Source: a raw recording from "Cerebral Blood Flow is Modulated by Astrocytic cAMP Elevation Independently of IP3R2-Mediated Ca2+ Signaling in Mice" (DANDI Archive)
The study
Astrocytes wrap the brain's blood vessels. The authors ask whether raising astrocyte cAMP changes vessel diameter, and whether calcium release through the IP3 receptor type 2 is needed. In test mice, astrocytes carry bPAC, a bacterial enzyme that makes cAMP under blue light.

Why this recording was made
It is one of many, and was not chosen for what it shows. This is a control for the bPAC mice: a 10-week-old female C57BL/6j under ketamine-xylazine, given a 1 s blue-light pulse. Somatosensory cortex is seen from above with a one-photon macroscope. A red astrocyte calcium indicator (not named) brightens as calcium rises; vessels are dark and single cells are not resolved. Left: fluorescence. Right: smoothed change from the first 14 s, from -20% (black) through mid-grey (none) to +20% (white). The clip runs 0 to 89.4 s, 0.6 s per frame, each averaging 3 raw frames (5 per s); it is an excerpt of a longer recording. Blue light is on from 14.2 to 15.2 s; the even flash then is light leaking into the camera. Blood volume, movement and bleaching also alter brightness; motion and bleaching are uncorrected. Scale is not recorded; orientation may be rotated or mirrored.

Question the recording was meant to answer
In a control mouse, does the astrocyte calcium signal change after blue light and, if so, when and where?

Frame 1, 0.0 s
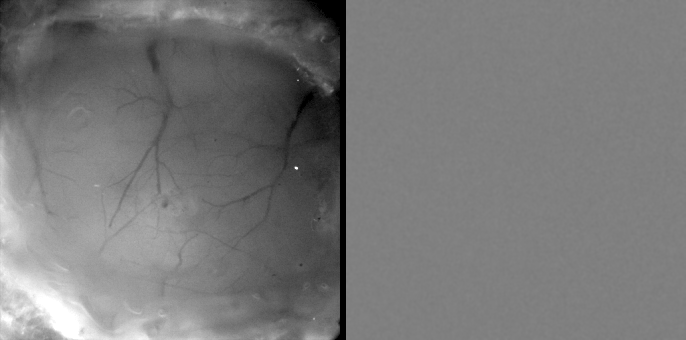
Astrocytes fill the cortex between these vessels, and their endfeet wrap the vessel walls, a position from which they could influence vascular tone. Their calcium typically rises when transmitters such as noradrenaline act on Gq-coupled receptors; IP3 then opens type 2 IP3 receptors on the endoplasmic reticulum. In the test mice, bPAC adds a light-driven cAMP supply, to ask whether cAMP changes vessel diameter and whether this calcium release is needed. As a bPAC control, this mouse should make no light-driven cAMP, so any response would have to come from the light itself (through warming, the eyes or the indicator, for example) or from spontaneous activity.

The surface vessels stand out as dark, branching trees because blood absorbs light; arteries and veins cannot be told apart securely here. The paler tissue between them pools indicator signal from many astrocytes, while the very bright rim is probably bone, membrane or window edge rather than high calcium.

Before the pulse, the astrocyte population is at baseline: the change map is nearly uniform mid-grey, with no local rise or wave. Ketamine-xylazine probably contributes to this quiet, since in other work anaesthesia suppresses astrocyte calcium and xylazine lowers noradrenaline release. One frame cannot exclude slow or single-cell activity.

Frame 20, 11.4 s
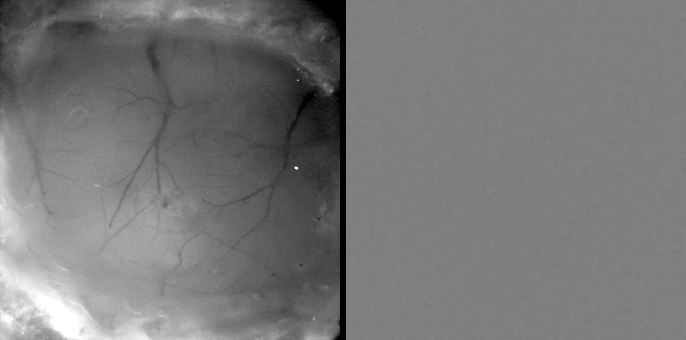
The astrocyte population stayed at rest through these 11.4 s before the light: the change map keeps to near mid-grey across the whole cortex, with no patch brightening, no wave spreading and no halo along the vessels. The faint shifts in overall level between frames come and go and affect the whole field together, so they are more likely lamp, breathing or blood-volume fluctuation than calcium. The surface vessels also hold their course and apparent width, giving no sign of a large spontaneous dilation or constriction, though small diameter changes could escape this view.

This firms up the earlier single-frame reading by ruling out a large, synchronous calcium rise over several seconds. Brief events in single astrocytes or fine processes would average away here. Because the map is referenced to this same period, flatness is partly built in, but a transient would still have stood out. The coming pulse therefore meets a steady baseline.

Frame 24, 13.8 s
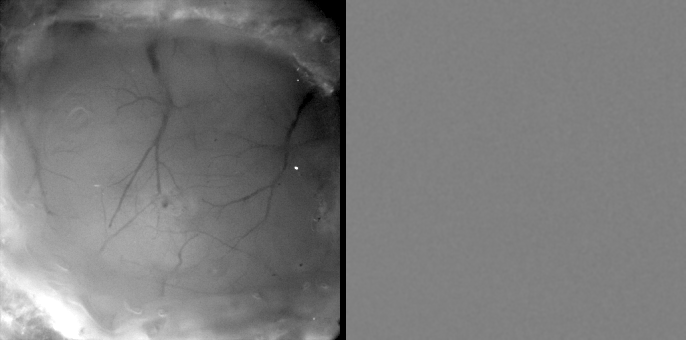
The astrocyte population is still at rest in this last frame before the light's flash appears. The change map stays within its frame-to-frame flicker around mid-grey, even where it varied most, and neither the tissue between the vessels nor the vessel borders brighten. No large, synchronous calcium rise is therefore already under way as the pulse arrives. The surface vessels also keep their course and apparent width, so there is no visible sign of a spontaneous change in tone.

This matters for timing. A calcium rise driven by IP3 typically takes from under a second to several seconds to build and outlasts its trigger, whereas light leaking into the camera should vanish when the pulse ends. In this control, a signal that persists or spreads after 15.2 s would therefore deserve a biological explanation, though a coincident spontaneous event or a blood-volume change would still have to be considered.

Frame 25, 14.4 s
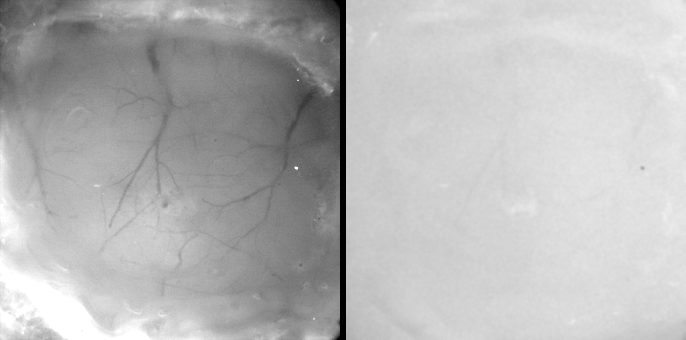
The blue light is now reaching the cortex, and nothing in this frame can be assigned to the astrocytes. The whole change map jumps at once by about 13-14% on average: 12-15% across most tissue, about 10-14% over the bright rim, and as much in the dark corner outside the cortex. A calcium rise would not be expected to include the rim, if that is bone or membrane as suspected, nor to appear everywhere within 0.6 s without a focus or a spreading front. Light leaking into the camera explains it better, because a similar amount of added light makes a larger percentage where the tissue was dim.

The weak pattern within the flash also fits optics. The vessels gain slightly less, probably because haemoglobin absorbs blue light strongly, so these faint lines do not indicate dilation. The pale area near the central vessel's end gains about 1.5% more than its surroundings, probably by scattering light back, while the bright speck gains less, probably because the same added light is a smaller fraction of something already so bright.

The vessels keep their course and apparent width. A small calcium change could be hidden beneath the flash, so the frames after 15.2 s must decide.

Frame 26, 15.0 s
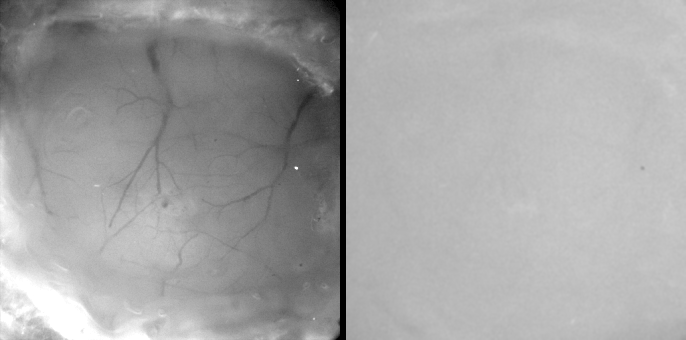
Almost all of the signal is still leaked light as the pulse comes to an end, but the middle of the cortex keeps slightly more of it than the rim does. The change map falls from about +13.5% to about +9.4%. A 1 s pulse spans five raw frames; if three fell in the previous averaged frame and two in this one, leaked light alone would leave about two-thirds. The upper rim and the dark corner outside the cortex keep 67-68%, as expected, so the partial fall does not mean that calcium is decaying. The mid-cortex keeps about 73%, an excess of nearly 1% that fades smoothly outward.

That excess is broad and does not follow the vessels or copy the flash, which was stronger on the dimmer side of the cortex. It could be the indicator itself responding to blue light, or a small calcium rise; beneath the flash the two cannot be separated. The vessel lines, the pale area near the central vessel's end and the speck lose contrast with the flash, which supports the optical reading of that pattern. The surface vessels keep their apparent width, so no large change in tone is visible, though a vascular response could still be developing.

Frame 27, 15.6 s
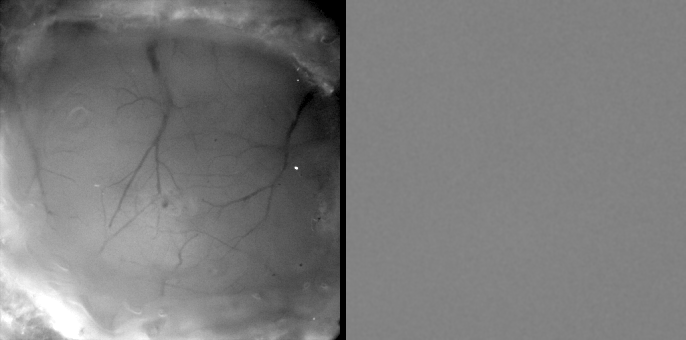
The leaked light is gone now that the pulse has ended, but a small signal of about half a percent lingers over the middle of the cortex. The change map drops within one frame from about +9.4% to +0.4% on average, and the vessel lines, pale area and speck vanish with the flash. Calcium in astrocytes usually takes seconds to be pumped back into stores and out of the cell, so a real rise of the flash's size should have left a large tail. This confirms that the flash was leaked light.

The remnant is different. It reaches roughly 0.6-0.7% in mid-cortex and fades toward the margins, with almost nothing over the upper rim or the dark corner, so leftover leak is unlikely. It matches the small mid-cortex excess at 15.0 s. Some mApple-based red calcium indicators brighten after blue light without any calcium change, and R-GECO1 returns with a half-life of 0.6-0.9 s (PMC3586699). Such photoactivation probably explains it, though the indicator is unnamed and a very small, brief calcium rise cannot be excluded.

The surface vessels keep their apparent width. A large, fast response is therefore unlikely, but one that builds over seconds, as IP3-driven release or a blood-volume change might, remains possible.

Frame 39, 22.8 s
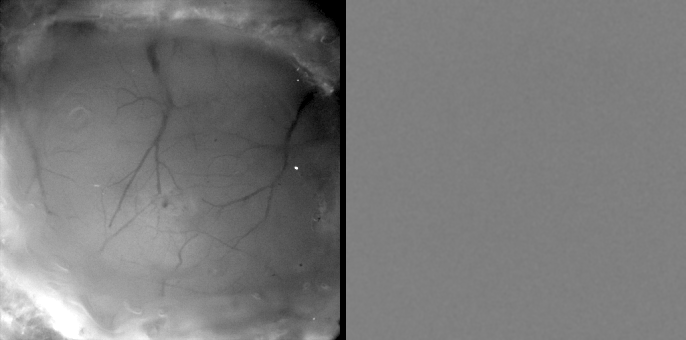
The astrocyte population has stayed at rest for more than 7 s after the light, with no delayed calcium rise. The small mid-cortex brightening seen at 15.6 s was gone by the next frame. That brevity suits photoactivated indicator better than astrocyte calcium, which usually lingers for seconds. The change map then stays near mid-grey, with no focus, spreading front or halo along the vessels. Mid-cortex sinks by only about 0.2-0.3% relative to the margins, so calcium need not have fallen.

This covers the seconds in which IP3-driven release usually builds; in a bPAC mouse of the same dataset the signal rose by at least 50%, peaking about 2.5 s after a shorter pulse. The slow response left open at 15.6 s is therefore much less likely. The flatness also argues against a large astrocyte response to warming or to light reaching the eyes, although anaesthesia could blunt the latter.

Blue light can relax arterioles directly in naive mice without raising astrocyte calcium (PMC5290324). Here the main surface vessels keep their width to within a few percent, and the map shows neither vessel-shaped lines nor a local darkening from added blood. The visible trunks may be veins, though, so small arteriolar changes, single-cell events and later responses remain possible.

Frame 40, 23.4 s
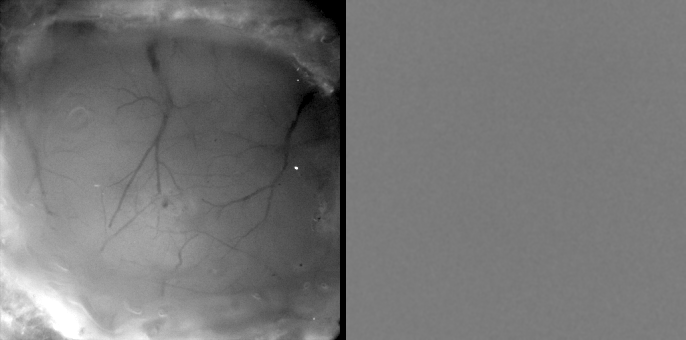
The astrocyte population remains at rest, now about 8 s after the light. The change map darkens by about 0.6% within 0.6 s, almost evenly across tissue, vessels, the bright rim and the dark corner outside the cortex. This single step is nearly twice the largest frame-to-frame change before the pulse and takes the field below its earlier range, so it is a real change in brightness, but its evenness means it does not count as a calcium event. A real fall in astrocyte calcium should spare the rim, if that is bone or membrane, and resting calcium leaves little room for an abrupt drop. Added blood would probably darken the tissue unevenly, following the vessels, yet no vessel pattern appears and the surface vessels keep their apparent width. A small drop in lamp output is the likelier cause, though one frame cannot prove it.

The reading from 22.8 s therefore stands: no large, delayed response to the light is visible. If the dimming persists or deepens, bleaching or a slow blood-volume change would need to be considered.

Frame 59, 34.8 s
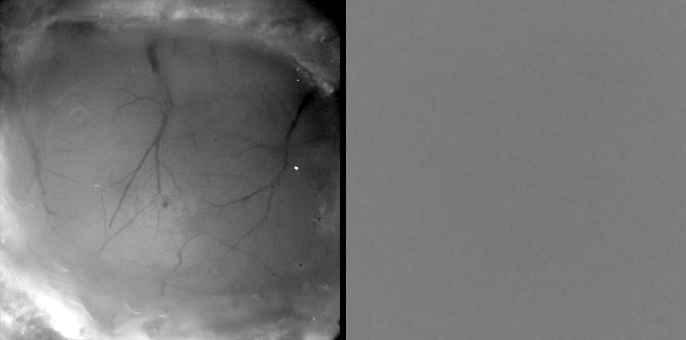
The astrocyte population stays at rest to almost 20 s after the light, with no late calcium rise. The change map drifts by only a fraction of a percent, without a focus, a spreading front or a vessel-shaped pattern. It stays just below mid-grey, so the step down at 23.4 s has not reversed, and it has hardly deepened. A lasting small drop in lamp output explains so even an offset best; slight bleaching or a small blood-volume change may add to it, and falling calcium is not needed. The surface vessels keep their course and apparent width, giving no sign of a slow change in tone.

This window matters for the comparison. In neurons, a current driven by bPAC-made cAMP peaks about a second after a brief light pulse and takes about 10 s to halve (PMC8522238), so cAMP could still be raised in test mice at these times. In a bPAC mouse of the same dataset the calcium signal had passed its peak by now but was still several percent above baseline. Here, without bPAC, light alone produces no visible counterpart. One control cannot settle this, and single-cell events remain hidden.

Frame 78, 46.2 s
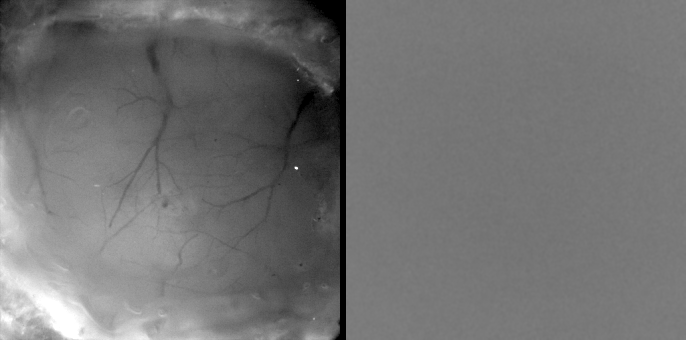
The astrocyte population is still at rest 31 s after the light, with no calcium rise that starts, spreads or follows the vessels. The change map has sunk by a further 0.4% or so on average, and the middle of the cortex is now measurably darker than its margins: about 1.6% below baseline, against about 0.7% over the bright lower rim. The difference is smooth, without an edge or a vessel pattern, so it is not a local event. Gradual bleaching of the indicator probably contributes, because the indicator signal comes mainly from the cortex, and slightly more blood in the tissue could look similar; a slow fall in resting calcium cannot be excluded but is not needed.

The surface vessels keep their course and apparent width, so a slow, large change in tone is also not visible. This extends the negative result through more of the period in which bPAC-made cAMP could still be acting in test mice. Events in single astrocytes or endfeet would remain hidden.

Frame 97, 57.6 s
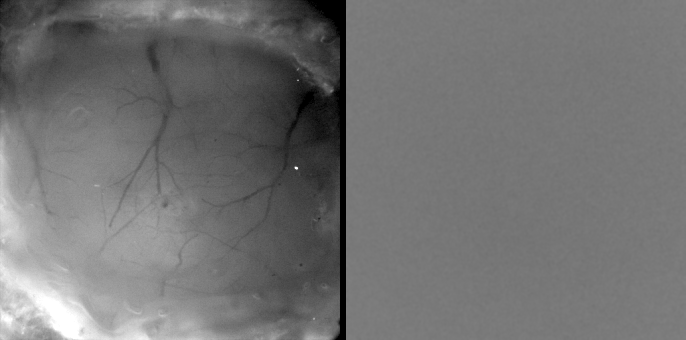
The astrocyte population remains at rest 42 s after the light, with no calcium rise, wave or vessel-shaped signal. The change map holds a little over 1% below baseline and varies only within its usual flicker, so the slight dimming has neither clearly deepened nor recovered. The darker middle persists at about the same strength, roughly 0.8% below the margins. Slow bleaching or a little extra blood in the tissue could explain it, and the map cannot separate these from a very small fall in resting calcium. The pause in dimming shows that steady bleaching is not the only influence on brightness.

The surface vessels keep their course and apparent width, so no large change in tone is visible. If cAMP in test mice outlasts the pulse by some tens of seconds, this control now covers much of that period without a light-only counterpart. Brief events in single astrocytes or endfeet would still average away.

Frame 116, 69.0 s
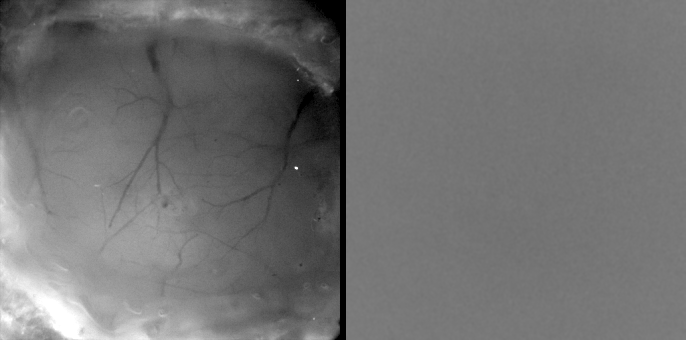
The astrocyte population is still at rest almost 54 s after the light, with no calcium rise that starts, spreads or follows the vessels. The dimming has resumed after its pause: the change map is down by a further 0.3-0.4%, a slow sustained fall that exceeds the typical flicker between neighbouring frames. The middle of the cortex is now about 2% below baseline and the margins about 1%, but the difference remains smooth and has not become a local event. Slow bleaching or slightly more blood in the tissue remains enough to explain the offset.

The surface vessels keep their course and apparent width. Arterioles in other work often widen and narrow rhythmically about once every ten seconds, yet no such cycle stands out in the map here; anaesthesia, small amplitude or the coarse view could each account for that. With neither a calcium response nor a large vascular one, a delayed effect of the light alone looks less likely still, although events in single astrocytes or endfeet stay beyond reach.

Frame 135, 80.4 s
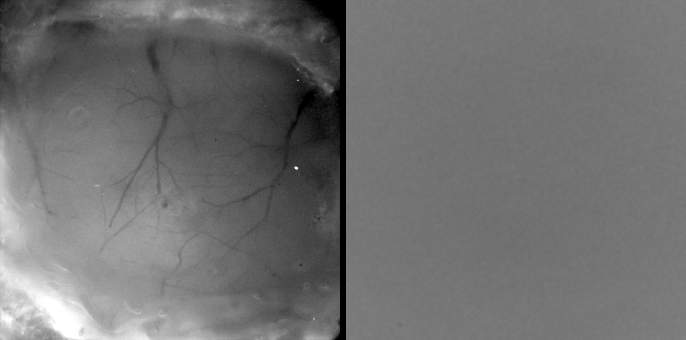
The astrocyte population stays at rest to 65 s after the light, with no calcium rise that starts, spreads or follows the vessels. The change map is about 1.7% below baseline on average and has moved by only 0.2-0.3% over this interval. The middle of the cortex is about 2.2% down and the margins about 1%, without a sharp border or a vessel pattern. That shape could come from more bleaching under the brightest illumination or slightly more blood in the tissue; a very small fall in resting calcium remains possible. The clearest local marks are a tiny dark dot that has appeared over the bright rim, probably debris or slight movement, and a faint lighter one at the bright speck, which dims less than the cortex around it, as an object without indicator would. Neither is astrocyte activity.

The surface vessels keep their course and apparent width. The negative result therefore now extends past a minute, beyond the time when a direct effect of a 1 s pulse would be expected to begin.

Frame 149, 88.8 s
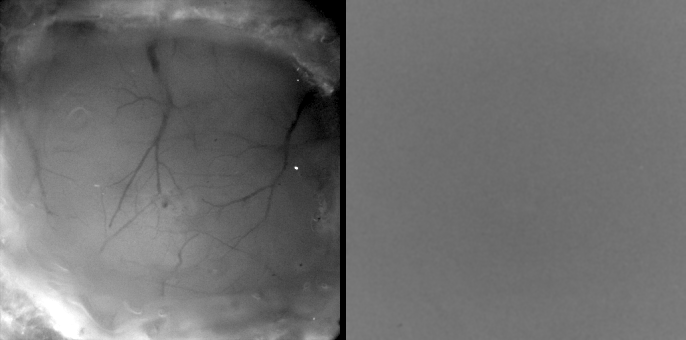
The astrocyte population shows no calcium rise almost 74 s after the light: nothing starts, spreads or follows the vessels. The change map is now a little over 2% below baseline, with the middle of the cortex near 3% and the lower rim near 1.2%. Most of the newest loss, about 0.7% in the middle, came in the last 8 s or so, faster than before. Bleaching under constant light should not speed up, so slightly more blood in the tissue or a lamp change probably adds to it; a very small fall in resting calcium cannot be excluded. A faint lighter trace at the pale area near the central vessel's end has built up slowly because that area dims less than its surroundings, so it does not count as an astrocyte event. The surface vessels keep their course and apparent width.

For this control mouse, the answer is therefore no delayed or lasting rise in astrocyte calcium: the clear signals were leaked light that ended with the pulse and a half-percent mid-cortex afterglow lasting about one frame. A light response in bPAC mice under matching conditions would be hard to blame on light alone, although one animal, without single-cell resolution, cannot settle that.

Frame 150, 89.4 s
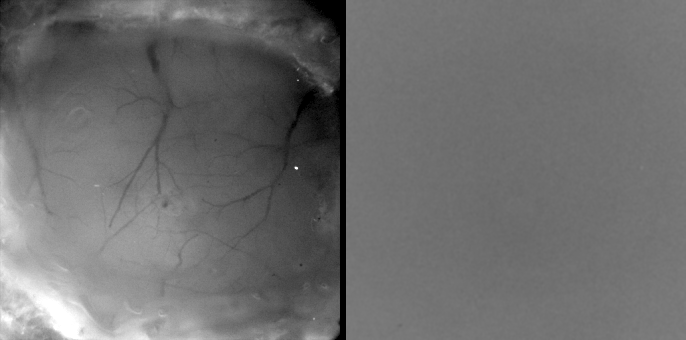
The astrocyte population ends the clip with no calcium rise, 74 s after the light. The change map shifts by no more than its usual flicker over this last 0.6 s, and stays about 2% below baseline, with the middle of the cortex near 3%. The faint lighter trace near the central vessel's end has neither brightened nor spread, as a growing calcium event would be expected to do. The surface vessels keep their course and apparent width.

The conclusion at 88.8 s therefore stands: in this control no delayed or lasting astrocyte calcium rise follows the light at any time or place visible here. Apart from leaked light, the only change tied to the pulse is the half-percent afterglow at 15.6 s, probably photoactivated indicator. The slow dimming is still probably a mixture of bleaching, lamp drift and perhaps a little extra blood, though a very small fall in resting calcium cannot be excluded. Single-cell events and small diameter changes remain untested.

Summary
Astrocytes fill the cortex between the vessels and wrap vessel walls with their endfeet. When Gq-coupled receptors are activated, IP3 can release calcium from their stores through type 2 receptors. bPAC would add light-driven cAMP, but this control mouse should lack it.

From 0 to 13.8 s the astrocyte population was at rest, with no local rise or spreading wave. At 14.4 s the signal jumped by about 13.5% on average, in tissue and bright rim together, then fell to about 9.4% at 15.0 s. This matches leaked light. At 15.6 s the leak was gone, but mid-cortex stayed about half a percent high, and by 16.2 s that had faded too. No later rise began, spread or followed the vessels. At 23.4 s the whole field, rim included, stepped down by about 0.6%, probably a lamp change. The signal then sank slowly, with a pause near 50-57 s and a faster fall after 81 s, ending about 2% below baseline, near 3% in mid-cortex and 1.2% over the lower rim. The main surface vessels kept their width to within a few percent. Ketamine-xylazine probably contributed to the quiet.

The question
No delayed or lasting astrocyte calcium rise follows blue light in this control. The 14.4 and 15.0 s frames are dominated by the flash, which includes the rim. At 15.0 and 15.6 s a small excess, at most about 1%, lies over mid-cortex and not over the upper rim. It is probably the red indicator responding to blue light, since R-GECO1 does so with a half-life of 0.6-0.9 s (PMC3586699), but a very small, brief calcium rise cannot be excluded. The frames from 16.2 to 89.4 s show no rise, only diffuse dimming that is not clearly tied to the light. By contrast, in a bPAC mouse of the same dataset the cortical signal rose by at least 50%, peaking about 2.5 s after a 200 ms pulse.

The movie answers clearly for a large or widespread rise after the pulse, but only partly overall. A small rise during the flash, a very small fall in resting calcium, and events in single astrocytes or endfeet could be missed. One animal cannot establish how all controls behave.

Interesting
1. The mid-cortex afterglow at 15.0-15.6 s differs in shape from the flash and lasts about one frame. Weak versions appear in two other controls given 1 s pulses. Confidence that it exists is high, that it is photoactivated indicator moderate. The same pulse over a calcium-insensitive indicator mutant, at graded light doses, would test this.

2. Mid-cortex dims more than its margins, clearly by 46.2 s. Bleaching is likely, as three other controls were already dimming this way before their pulse, but the pause and late speed-up suggest that blood volume or lamp drift adds to it. Confidence in the dimming is high, in its cause low. Recordings without blue light, a calcium-insensitive red fluorophore and reflectance imaging of haemoglobin would separate these.

3. Neither a spontaneous calcium wave nor an obvious vessel rhythm appears in 89 s. Anaesthesia may suppress astrocyte activity and vasomotion, so this control may understate light responses possible in awake mice; blue light alone can dilate arterioles in naive mice without astrocyte calcium rises (PMC5290324). Confidence is low, because coarse imaging could hide both. Awake recordings of the same mouse, with two-photon imaging of endfeet and vessel diameter, would test this.

4. A pale patch surrounds a dark spot near the central vessel's end, gained more signal during the flash and later dimmed slightly less. It could be an injection site, scarred tissue or a vessel diving inward; this is a guess. Histology for GFAP and the indicator, plus vessel labelling, would help.

